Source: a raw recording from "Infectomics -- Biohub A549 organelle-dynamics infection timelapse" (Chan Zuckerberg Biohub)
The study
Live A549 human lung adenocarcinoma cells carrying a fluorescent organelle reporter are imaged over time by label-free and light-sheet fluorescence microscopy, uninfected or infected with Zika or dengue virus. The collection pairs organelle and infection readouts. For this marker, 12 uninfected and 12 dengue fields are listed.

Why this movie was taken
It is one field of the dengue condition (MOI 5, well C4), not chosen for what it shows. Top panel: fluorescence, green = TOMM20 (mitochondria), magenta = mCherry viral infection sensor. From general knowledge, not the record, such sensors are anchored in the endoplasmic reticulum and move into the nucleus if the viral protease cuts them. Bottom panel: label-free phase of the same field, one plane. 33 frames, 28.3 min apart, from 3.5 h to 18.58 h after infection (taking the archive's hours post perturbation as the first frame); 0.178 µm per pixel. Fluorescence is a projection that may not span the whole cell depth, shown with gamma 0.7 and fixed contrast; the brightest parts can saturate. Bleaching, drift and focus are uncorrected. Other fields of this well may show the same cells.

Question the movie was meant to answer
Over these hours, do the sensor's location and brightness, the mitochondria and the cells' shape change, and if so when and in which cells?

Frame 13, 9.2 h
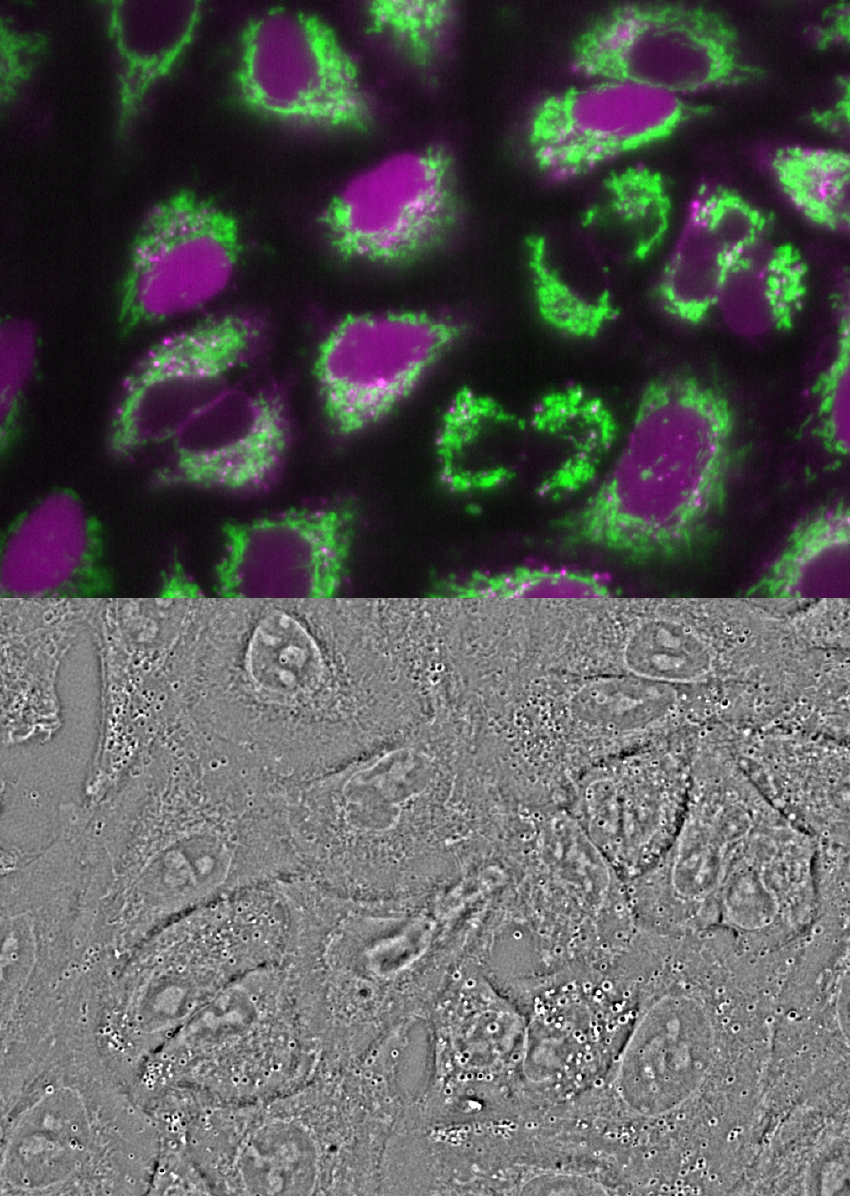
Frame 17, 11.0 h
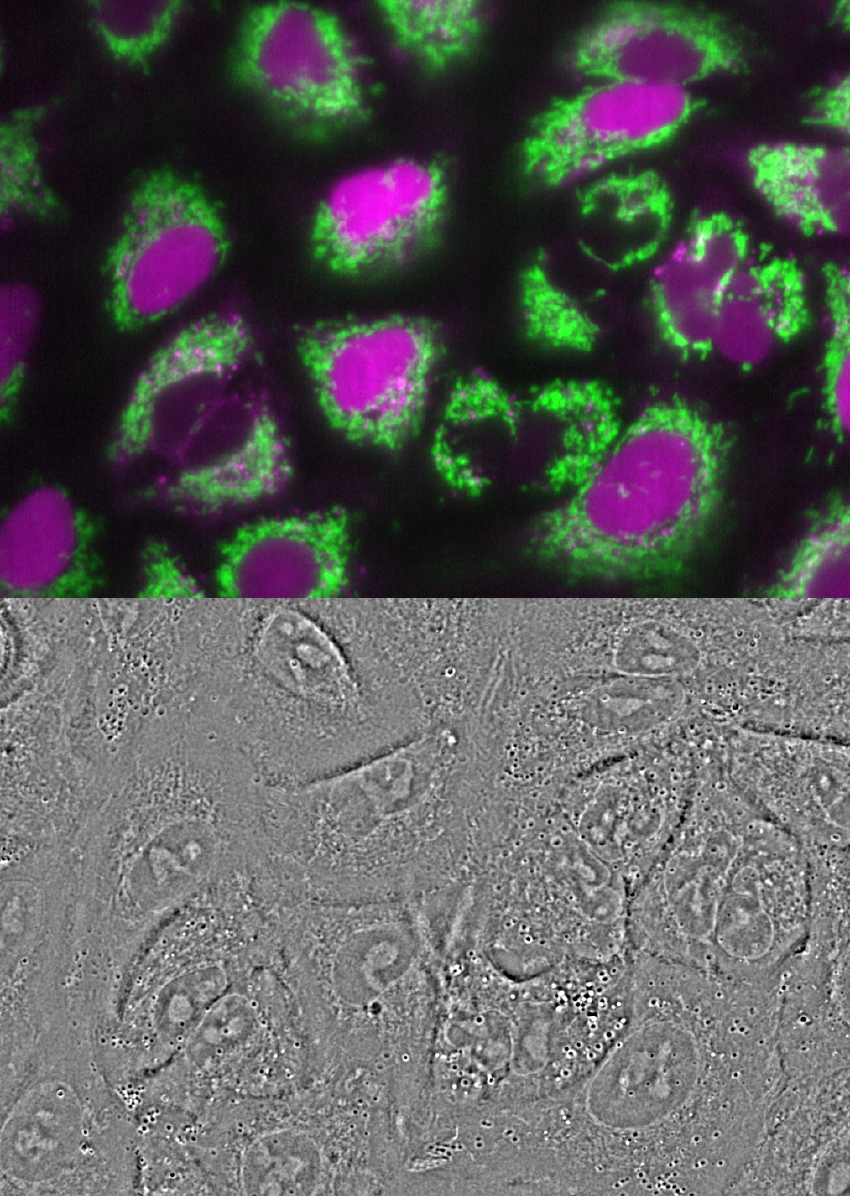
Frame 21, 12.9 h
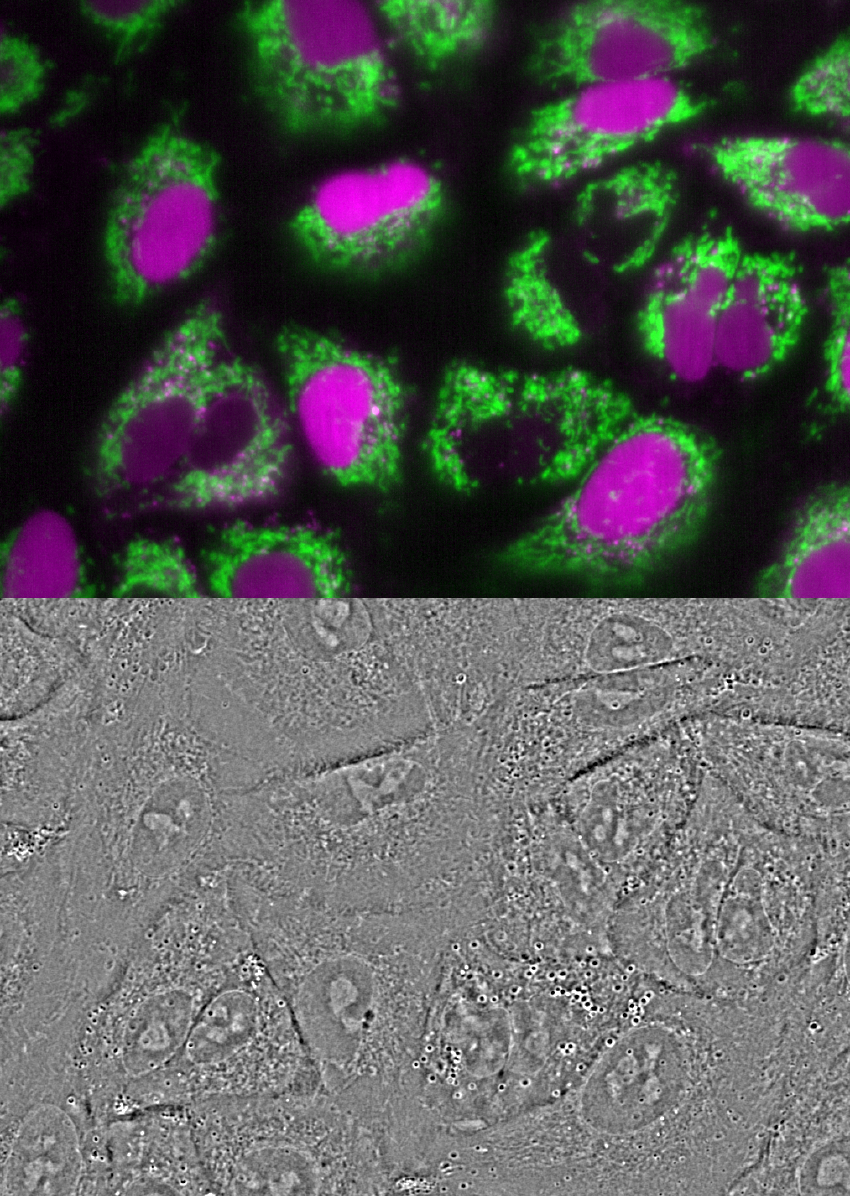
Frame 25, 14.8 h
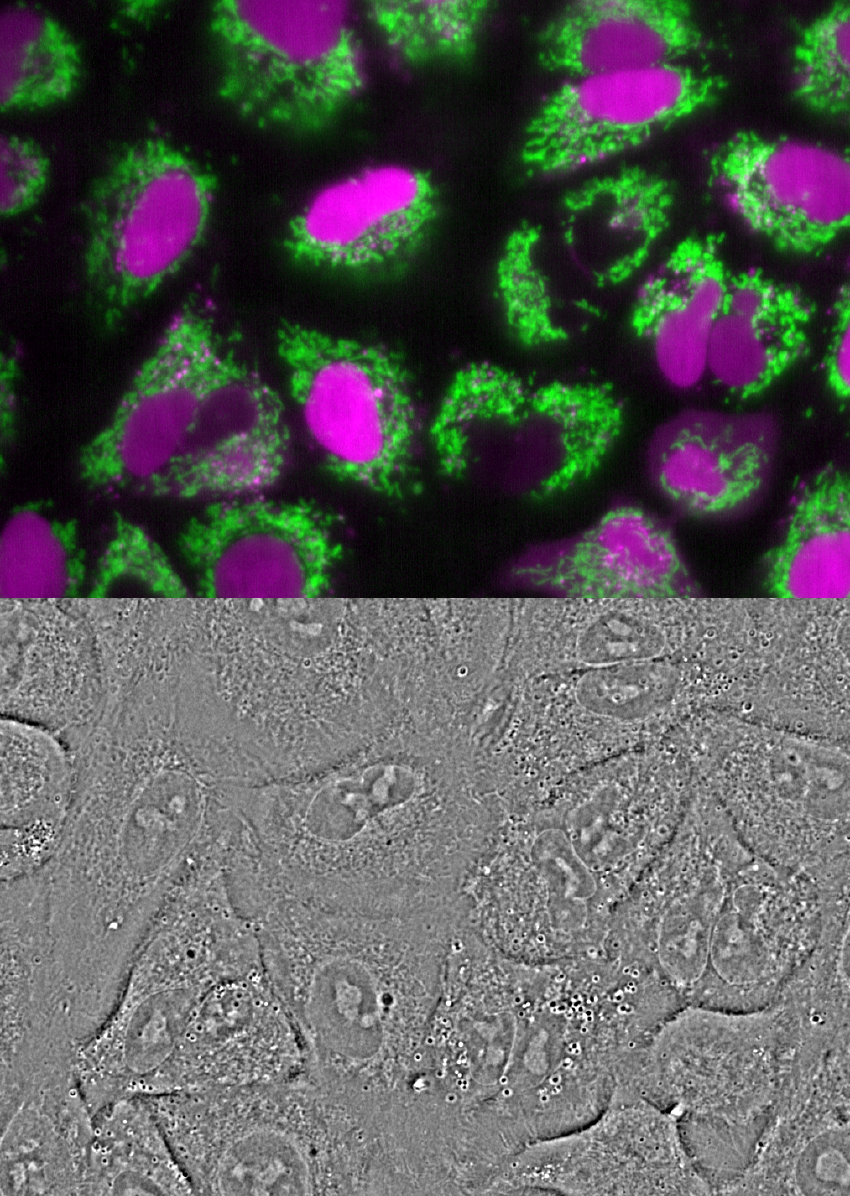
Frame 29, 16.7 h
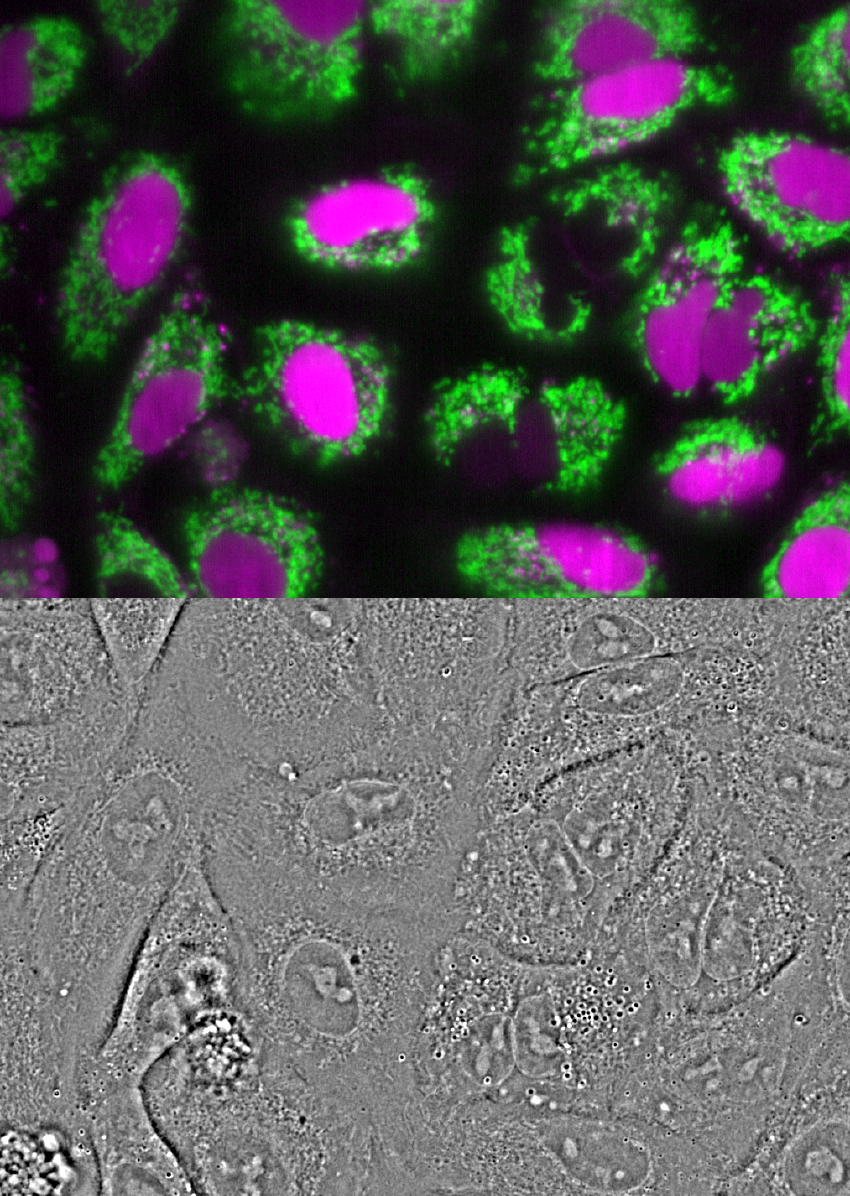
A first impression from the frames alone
The nuclear sensor response follows a cell-state split seen in label-free phase: smooth flat cells fill early and bright, granular cells in tight pairs fill late, faintly or not at all. Frames: the early and bright responders are flat and nearly featureless in phase. The late, faint or non-responding cells are thick, packed with refractile granules and grouped in pairs or clusters. The granular look of several of these cells comes before the divergence in sensor. Inference: a pre-existing cell state (lipid or vesicle content, compactness, junctional contact, reporter expression) may set susceptibility or reporter level. The notes explain heterogeneity only by reporter amount or independent infection. Caveat: there are few cells, and some granular cells also carry little reporter from the start.

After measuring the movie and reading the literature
Grainy look does not predict dengue sensor response
In one field of dengue-treated lung cells, most grainy or paired cells showed a late, weak or absent infection signal, but in two other fields of the same well 14 of 15 grainy nuclei brightened beyond anything in uninfected cells, and brightness mostly followed how much sensor a cell carried at the start.

The reader noticed that in one dengue field flat, smooth cells sent the sensor into their nuclei early and brightly, while granular cells in tight pairs did so late, faintly or never, and proposed a pre-existing cell state.

The tests that would decide cause, a viral stain, blinded scoring, cell height and independent wells, could not be run here. The main test that could be run, repetition in other fields, came out against the rule.

In the main field the contrast is visible. Four smooth cells reach 143-255 by 15.3 h; six granular nuclei (three sibling groups) reach 7-86. Granularity tracks onset, rho 0.81 in 13 units, but the onset threshold scores the nearly sensor-free pair as never responding although both nuclei visibly fill from about 10.6-12 h, which inflates that number. The link to brightness falls to -0.41 (p 0.16) when siblings are merged. The right-hand granular pair fills (139, 87), and four other smooth cells reach only 89-109.

High gain separates three cases: a pair with little sensor that does respond; newborn sisters with a labelled rim and dark nuclei to the end; and a lower-left pair with ordinary sensor that is late or barely responds before one cell dies. The last two are real delays or failures of translocation. The sisters were one cell until about 7.3 h.

In two other fields of the well, 14 of 15 granular nuclei exceed the highest last-frame uninfected nucleus (47, n=21); granularity is unrelated to onset (rho -0.13, p 0.53, 27 units) or brightness (0.18, p 0.36). Brightness at 15.3 h follows initial reporter (rho 0.77, 40 units), though weakly in one field (0.50, p 0.09).

Against this reading: reporter amount does not predict timing (rho -0.10); over all 49 nuclei granularity still correlates with onset (0.35, p 0.013; merged 0.28, p 0.076), carried by the main field; its within-field partial correlations remain strong; two granular cells elsewhere are dim, with low ratio to initial reporter, and some others are late.

A delay in compact pairs is possible, but the class was chosen after the fact, the second field is not significant (p 0.17), and two later-dividing pairs in the third field are not late. The projection may miss depth and phase is one plane, so height could affect texture and brightness together; it could not create the dark nucleus within a bright rim.

I favour a local coincidence of reporter level and asynchronous infection (inference). No paper accompanies the record. The nearest work opened is a similar dengue reporter with onset near 8 h (PMC9640912); heterogeneous dengue infection is known (PMC5826272). Nothing new is established.

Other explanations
1. Granular state sets susceptibility (reader's inference), about 8%. For: main field rho 0.81 with onset, part of it from the threshold bias in F. Against: pooled rho -0.13 in 27 units elsewhere; 14 of 15 granular nuclei there respond.

2. Tight or compact pairs start later regardless of texture, about 15%. For: main, 4 pairs 12.7-20 h vs 8.6 h (p 0.003); C_4_002001, 3 pairs 10.7-13.5 vs 10.3 h (p 0.17). Against: class drawn by eye after seeing outcomes; F's 20 h is a threshold effect; pair a starts bright from rounding, which raises its threshold; pairs j and f in C_4_000000 were left out of the class and are not late (9.0-10.1 h). The pooled p<0.001 is circular.

3. Imaging or display effect, about 7%. The projection may miss depth, so cell height, compactness and focus could alter nuclear and perinuclear brightness and g (one phase plane) together; fixed contrast makes F look negative when it is not. It cannot turn G's bright rim and dark nucleus into a filled one, so that non-translocation is seen. Saturation only compresses the top. Height was not measured.

4. Sensor filling without virus: not seen in uninfected nuclei, 19-37 at f1 (n=19), 8-47 at f33 (n=21).

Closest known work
Nearest opened: PMC9640912 (opened), ER-anchored flavivirus protease reporter in live dengue-infected U2OS cells; onset about 8 h, half-maximum about 14 h in 23 cells. Same: sensor principle and timing. Differs: normalises to an ER marker; the passages read do not test phase texture or pairing.

PMC5826272 (opened, passages): extreme cell-to-cell heterogeneity of dengue and Zika RNA, no clear early cell-cycle effect. Same: heterogeneity. Differs: sequencing.

PMC10374626 (opened, passages): cell-state features predict at least 60% of variance in HSV-1 gene expression; cites cell cycle, size and neighbourhood effects. Same: the reader's general idea. Differs: virus, fixed imaging.

PMC11166935, PMC2760139, PMC12621716 (abstracts only): lipid-droplet changes or use in infection; granule identity is unknown here.

PMC7039541: tried, not available.

Left as new: nothing established; only the untested sister-pair delay.

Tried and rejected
Spot count for granularity: about 100 everywhere, could not separate the obviously granular F; replaced by band-pass fraction, which ranks F and rounded pair a (partly its dark edge) at the top and B, k, f, L at the bottom. One misplaced click corrected; one script crashed. Folder 'other8' was not opened by me and not used. Not run: ER-rim-normalised onset, blinded scoring, cell-height measure, other wells.

